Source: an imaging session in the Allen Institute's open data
# In motor cortex, cholinergic axons announce a lick and local neurons tell drinking from dry licking

A thirsty mouse watches a water spout creep towards its mouth. Sometimes it licks too early and touches dry metal. Sometimes it licks at the right moment and drinks. In this session, two parts of one patch of motor cortex treated those two acts very differently.

A faint signal from cholinergic axons, the fibres that bring acetylcholine from the basal forebrain, rose before the tongue arrived. It rose about as far for a dry lick as for a rewarded one. The signal from the cortical neurons among those fibres followed about a fifth of a second later, and was three and a half times larger for rewarded licks. That preference could appear before any water had been released, so the neurons probably reflect how the mouse sets out to drink as well as what it finds.

The experiment was designed to study something else: how a mouse learns to control one chosen neuron. That neuron changed little, if at all, and the mouse could have earned most of its water without changing it.

## The circuit and the experiment

Layer 2/3 of motor cortex combines sensory feedback with input from the thalamus and other cortical areas, and drives the deeper neurons that send commands out of the cortex. Cholinergic axons run through it and adjust how readily its neurons fire and its synapses change. These axons might mark rewards, and so tell the cortex which activity is worth repeating. They might also mark action, and prepare the cortex whenever the animal moves.

The mouse was a five-month-old male. Its cortical neurons, presumably mostly excitatory, made the red calcium sensor jRGECO1a. A virus injected into the basal forebrain put the green sensor jGCaMP8s into cholinergic axons. A two-photon microscope imaged both colours 19 times a second for 20 minutes. The field was half a millimetre wide and lay 130 µm deep in primary motor cortex, near the top of layer 2/3.

Each trial began with the spout withdrawing and a tone sounding. The brightness of one neuron, the conditioned neuron (identified here by how well it predicted the spout's speed), then drove the spout forward in nine steps. If the spout arrived within ten seconds, the next lick released water. The mouse succeeded on 115 of 116 completed trials. Its earlier training is not recorded.

The tongue could already reach the spout during the last few steps, which created a natural comparison. Among bouts of licking that followed a pause of at least 0.7 s, 83 released water at first contact. Another 60 met a dry, more distant spout, at least a second before any reward.

The images were dim, and only 102 neurons had clearly measurable activity. Fractions below refer to these cells and overstate how active the whole population is. A neuron's response is its change in brightness as a percentage of its resting level, after removing the glow of the surrounding tissue. The axons were too faint to follow singly, so their signal is pooled across the field. All times allow for a 0.32 s offset between the imaging and behaviour clocks.

## 1. Drinking is the main event for this patch of cortex

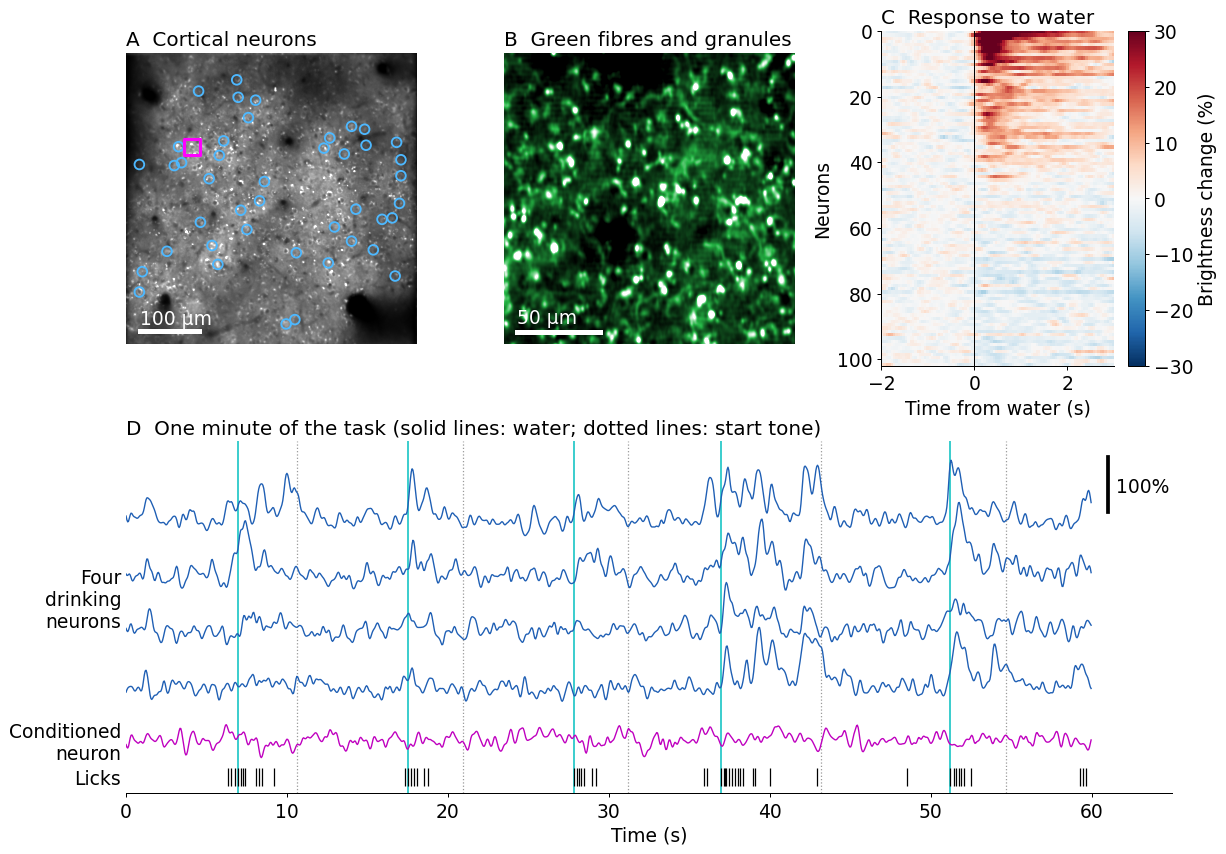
*A: the field, with drinking neurons circled and the conditioned neuron boxed. B: an enlargement in green, showing faint fibres among bright granules. C: mean responses on half the rewards, with cells ordered using the other half. D: four strong responders and the conditioned neuron.*

Of the 102 neurons, 43 brightened in the second after water arrived, by more than they did at randomly shifted times. I will call them drinking neurons. The typical one peaked 0.3 s after the rewarded lick at 19% above its previous level, and the strongest reached 65%. A second and a half after the water, the typical cell still held about a third of its peak. Between 10 and 25 other neurons dimmed slightly, depending on how much surrounding glow is removed.

The rest of the trial drew little response. At most two neurons brightened after the tone, and single steps of the spout had almost no effect. On 30 trials the spout reached its goal while the mouse was not licking, and the mouse then waited at least 0.7 s. No neuron responded to that arrival, which no tone announced. On the same trials, 38 responded once the mouse licked and drank. The circuit thus responded to collecting water rather than to completing the task.

Drinking neurons were mixed among the others. Neighbours within 50 µm belonged to the same class 50% of the time, against 51% by chance. They are probably bound together by shared input or selective connections, since position does not group them.

## 2. Cholinergic axons become active before the tongue arrives

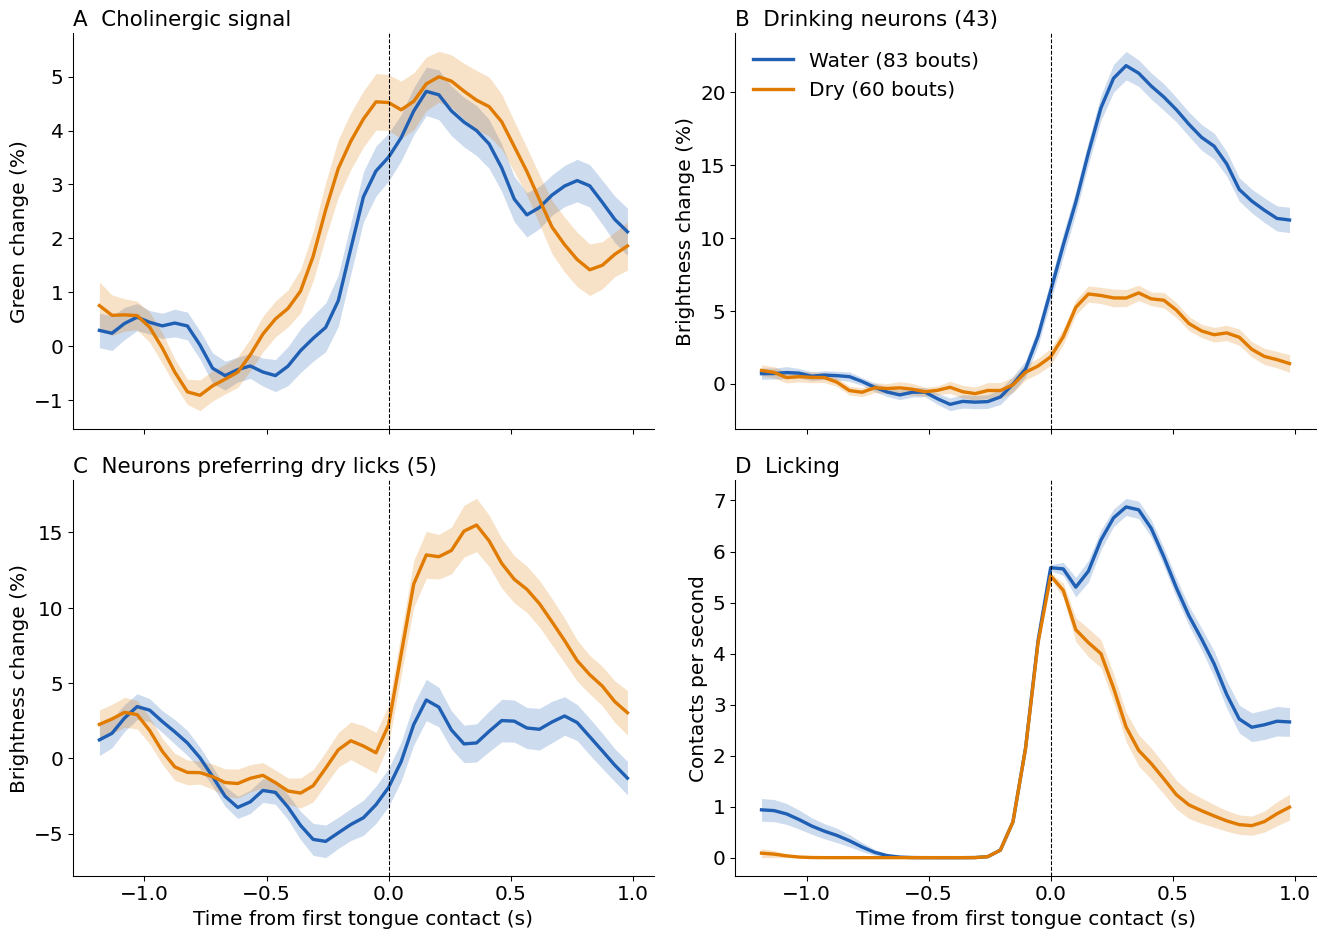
*Rewarded and dry bouts, aligned to first contact. Shading is the standard error across bouts. Curves are smoothed, which spreads each rise slightly backwards in time.*

The green signal rose by about 4% with each bout of licking. It was halfway to its peak 0.17 s before the tongue touched the spout. The brain itself shifts by about a micrometre when the mouse licks, and that shift was halfway up 0.07 s before contact. The drinking neurons reached their halfway point 0.06 s after contact. The green signal therefore led the red by 0.23 s (95% interval 0.19 to 0.27 s), and by about 0.16 s on rewarded bouts alone. The green sensor is faster than the red one, which probably explains part of that gap.

So small a signal could be an artefact, but three observations point to the axons:

- The rise was 4.7% in the quarter of the tissue richest in thin green fibres and 3.1% in the poorest quarter.
- Bright green granules in the same tissue changed by only 0.1 ± 0.6%. Movement or changing blood flow should have affected them too.
- Red light leaking into the green image could explain only about a twelfth of the rise. Just before contact, green was already up 2.7% while red had barely moved.

The axons did not need the tongue to touch the spout. On 179 occasions the brain shifted with no lick recorded nearby, presumably during fidgets or licks into the air. Green rose by about 3%, while the drinking neurons rose by only 2%. The tone produced no rise in the axons.

This agrees with other work. Cholinergic axons across the cortex follow whisking and locomotion (Collins and colleagues, eLife, 2023), and in visual cortex they signal whether the mouse is running (Yogesh and Keller, eLife, 2024). Their early rise here suggests that the basal forebrain receives a copy of the command to move, or shares the arousal that launches it.

## 3. Rewarded licks bring a similar cholinergic signal but triple the cortical one

Over the 0.7 s after first contact, the cholinergic signal rose by 3.7% with water and 4.1% without. The ratio was 0.9, with a 95% interval of 0.7 to 1.2. This comparison depends on subtracting a uniform green offset, probably stray light or electrical pickup, that came on with the tone and went off with the water. It was as large as the axons' response, but did not scale with tissue brightness.

In the same bouts, the drinking neurons rose by 17.4% with water and 5.0% without, a ratio of 3.5 (2.9 to 4.2). All 102 cells together gave a ratio of 3.4.

The axons' signal began earlier before dry contacts, perhaps because reaching a more distant spout takes longer. Kimchi and colleagues (eLife, 2024) also found cholinergic neurons active during unrewarded licks. These neurons can respond to reward itself, more strongly when it is surprising (Hegedüs and colleagues, iScience, 2022). Water was almost certain in this session, which may explain why it added so little. A few reward-sensitive fibres could also be hidden in the pooled signal.

The cortical preference is not just a matter of more licks, although rewarded bouts were longer. Among bouts with exactly three licks in the first 0.4 s, the neurons rose by 16.6% with water and 7.5% without (68 and 12 bouts). Brain movement was the same in those two groups.

Yet water cannot explain all of it. On 47 bouts the spout had been waiting at its goal for at least 0.7 s. The neurons were then already up 7% in the last tenth of a second before contact, with the water valve still shut, against 2% before dry licks. They went on to average 20%. When the spout had arrived less than a quarter of a second earlier (11 bouts), there was no head start and the response was 13%, still twice that to a dry spout one step short.

Brief bouts of resumed licking after a drink, with the spout in place but no new water, took the neurons to about half their rewarded level. They recruited a set of cells more like the rewarded pattern than the dry one (correlations of 0.84 and 0.64). These are therefore not simply reward cells. They probably combine the particular tongue and jaw movements of drinking, or the expectation of water, with sensation from the mouth. This session cannot separate those from the value of the reward.

## 4. A few neurons prefer dry licks

Five neurons responded significantly more to dry licks than to rewarded ones. One rose by 14% on a dry spout and not at all with water. Another rose by 24% on a dry spout and 10% with water.

The preference held up on fresh bouts. Cells picked for it on half the bouts gave 8 to 10% for dry licks and 1 to 3% for rewarded licks on the other half. By comparison, 27 drinking neurons significantly preferred water.

Dry licking is therefore more than a weak copy of drinking. These cells could signal that expected water is missing. A plainer guess is that they are tuned to a longer reach of the tongue, because every dry lick here was aimed at a spout still short of its goal. The 11 rewarded bouts that met a newly arrived spout favour that guess. Despite the water, the group rose by 12%, largely through its strongest cell, against 2% on other rewarded bouts.

## 5. Large events are rare, but one good neuron tells the two kinds of bout apart

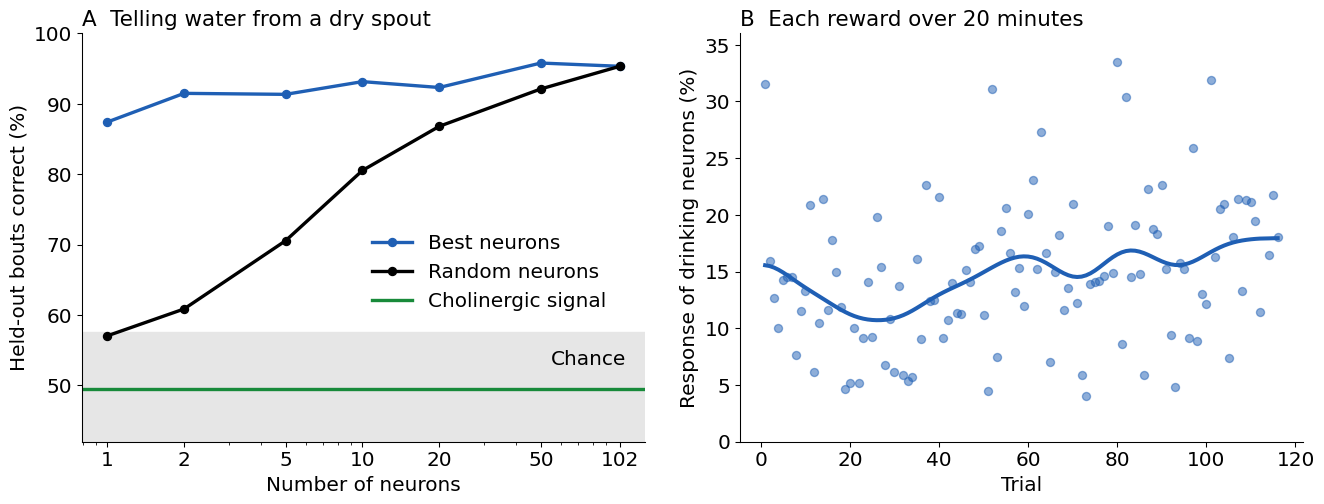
*A: accuracy in telling rewarded from dry bouts, on stretches of the session not used for training. Grey marks the range of chance. B: the mean response of the drinking neurons to each reward.*

Only large calcium events, roughly 50% above rest or more, stood clear of the noise. They probably reflect bursts of spikes. The median neuron produced 0.7 a minute and the busiest produced nine. The second after water made up 10% of the session but contained 37% of these events.

A typical reward evoked a large event in just six neurons. The most dependable cell produced one on 74% of rewards, and the median drinking neuron on 8%. Ten cells supplied 46% of the summed increase in brightness. The response thus has a small, reliable core and a wide fringe of weak or occasional contributors.

The best single neuron distinguished rewarded from dry bouts with 87% accuracy, where chance is 50%. The best two reached 91%, and all 102 reached 95%. It took about 20 random cells to match the best one. The pooled cholinergic signal scored 49%, though it is also a noisy measurement.

The population scored about 60% in the 0.3 s before contact and 93% in the 0.3 s after it. The tongue's behaviour diverged almost as quickly. Counting licks gave 63% by 0.3 s, 86% by 0.4 s and 89% by 0.7 s, about as good as the best neuron. The cells may therefore be shaping or reporting the switch into sustained drinking, and their accuracy does not show that they detect water itself.

## 6. The drinking response varies from drink to drink but does not wear out

The drinking neurons waxed and waned together. Their mean response ran from 6% to 22% across the middle four-fifths of rewards, and two separate halves of the group tracked each other with a correlation of 0.85.

Recent activity accounted for a little of this. The response averaged 12% when water arrived in the middle of ongoing licking, and 17% after a pause of more than 2.5 s. This could be adaptation that recovers over seconds, or simply a more vigorous start after a rest. Larger cholinergic rises went with larger cortical responses (correlation about 0.3), but that link was no longer reliable once licking, pauses, brain movement and time in the session were taken into account. There is no good evidence here that acetylcholine sets the size of each response.

Over 20 minutes the mouse appeared to grow less eager. Between the first and last 30 rewards, its median delay in collecting water lengthened from 0.3 to 0.9 s, and its late licks after each drink nearly halved. Yet the drinking neurons' response went from 12.6% to 16.6%, and the same cells carried it (correlation 0.92 across neurons). The cholinergic rise did not fade either.

The growth is uncertain, because pauses lengthened too and the surrounding tissue's response fell a little. The absence of fading fits a circuit concerned with the act of drinking better than one that tracks how much the water is wanted.

## 7. The conditioned neuron changed little, and little was required of it

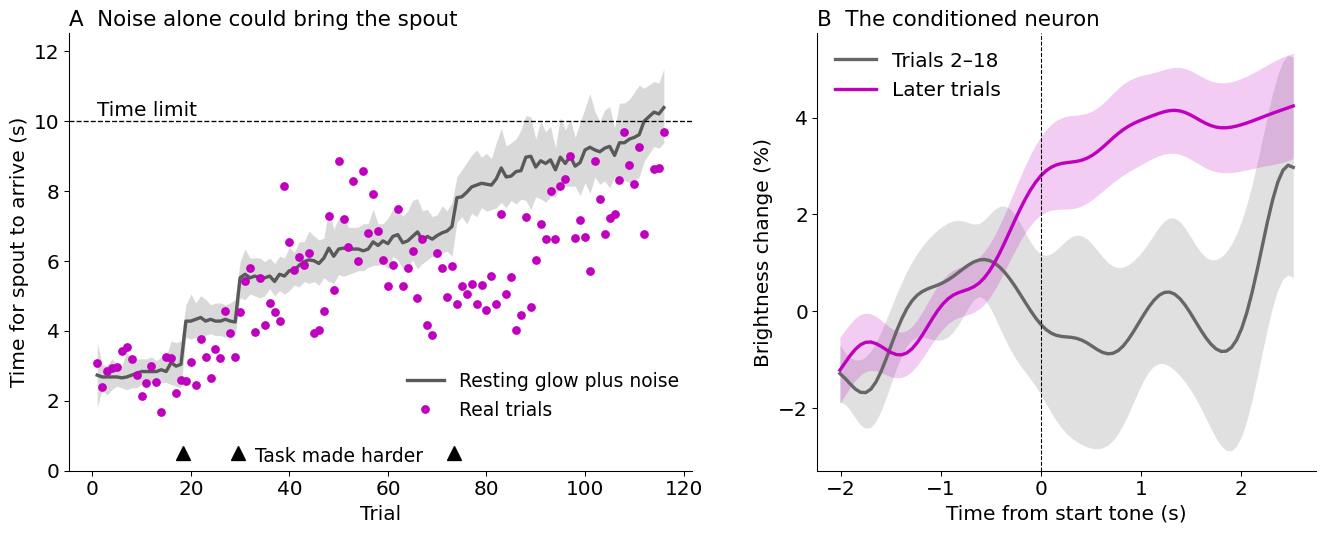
*A: real arrival times, and simulated times for a cell that keeps its early brightness, bleaches like other cells and otherwise shows only noise. B: the conditioned neuron around the start of the trial, before and after the task was first made harder.*

In this task, mice typically learn within tens of trials to raise the conditioned neuron's activity, and brief bursts produce most of the spout's movement (Daie and colleagues, bioRxiv, 2026). This session was different. The threshold for moving the spout lay so low that the neuron exceeded it 82% of the time while the mouse rested beforehand. About nine-tenths of the variance in the control signal was frame-to-frame noise. The spout therefore crept forward largely by itself.

The experimenter made the task harder three times, cutting the spout's sensitivity 3.5-fold in all. The median wait grew from 2.9 s to 3.3, 5.8 and finally 6.8 s. A simulated cell with nothing but a resting glow and noise would still have succeeded on 83 to 97% of trials, depending on how brightness is assumed to set speed. The near-perfect score is thus no evidence of learning.

There are nonetheless hints of change. The real spout arrived about a second sooner on average than the simulated one, 5.5 s against 6.5 s, because the neuron dimmed less over the session than most others. Before the first increase in difficulty, the neuron did not brighten at the start of a trial (−0.4%). Afterwards it rose by 3.6% (p = 0.015), moving from 50th to second among the 102 neurons on this measure.

Other results go against learning. At least five neurons changed more than it did, and the change was not significant in the trial's first second alone. The noisier live signal that actually drove the spout did not show it reliably. Shifting the neuron's activity in time left simulated waits almost unaltered, so its timing gained the mouse nothing measurable. The rise also began just before the tone, and may partly be recovery from dimming during the previous drink. At most, the neuron became slightly more active while the mouse waited.

## What this suggests about the system

In this one mouse, the cholinergic input to upper motor cortex behaved like a signal that an action is starting. It came early, accompanied movements that earned nothing, and changed little with success. The difference between drinking and dry licking appeared in a stable set of cortical neurons, so it probably has other sources, such as the plan for the lick before contact and sensation from the mouth after it.

One guess is that the two signals cooperate. Acetylcholine could make the circuit receptive during every attempt, while other inputs determine what is learned from it. That might also help explain why the conditioned neuron changed so little: water arrived almost regardless of what it did, and the cholinergic rise was tied to the mouse's own movements. Testing the idea would take a session in which reward is uncertain and truly depends on the neuron, with the axons silenced on some attempts.

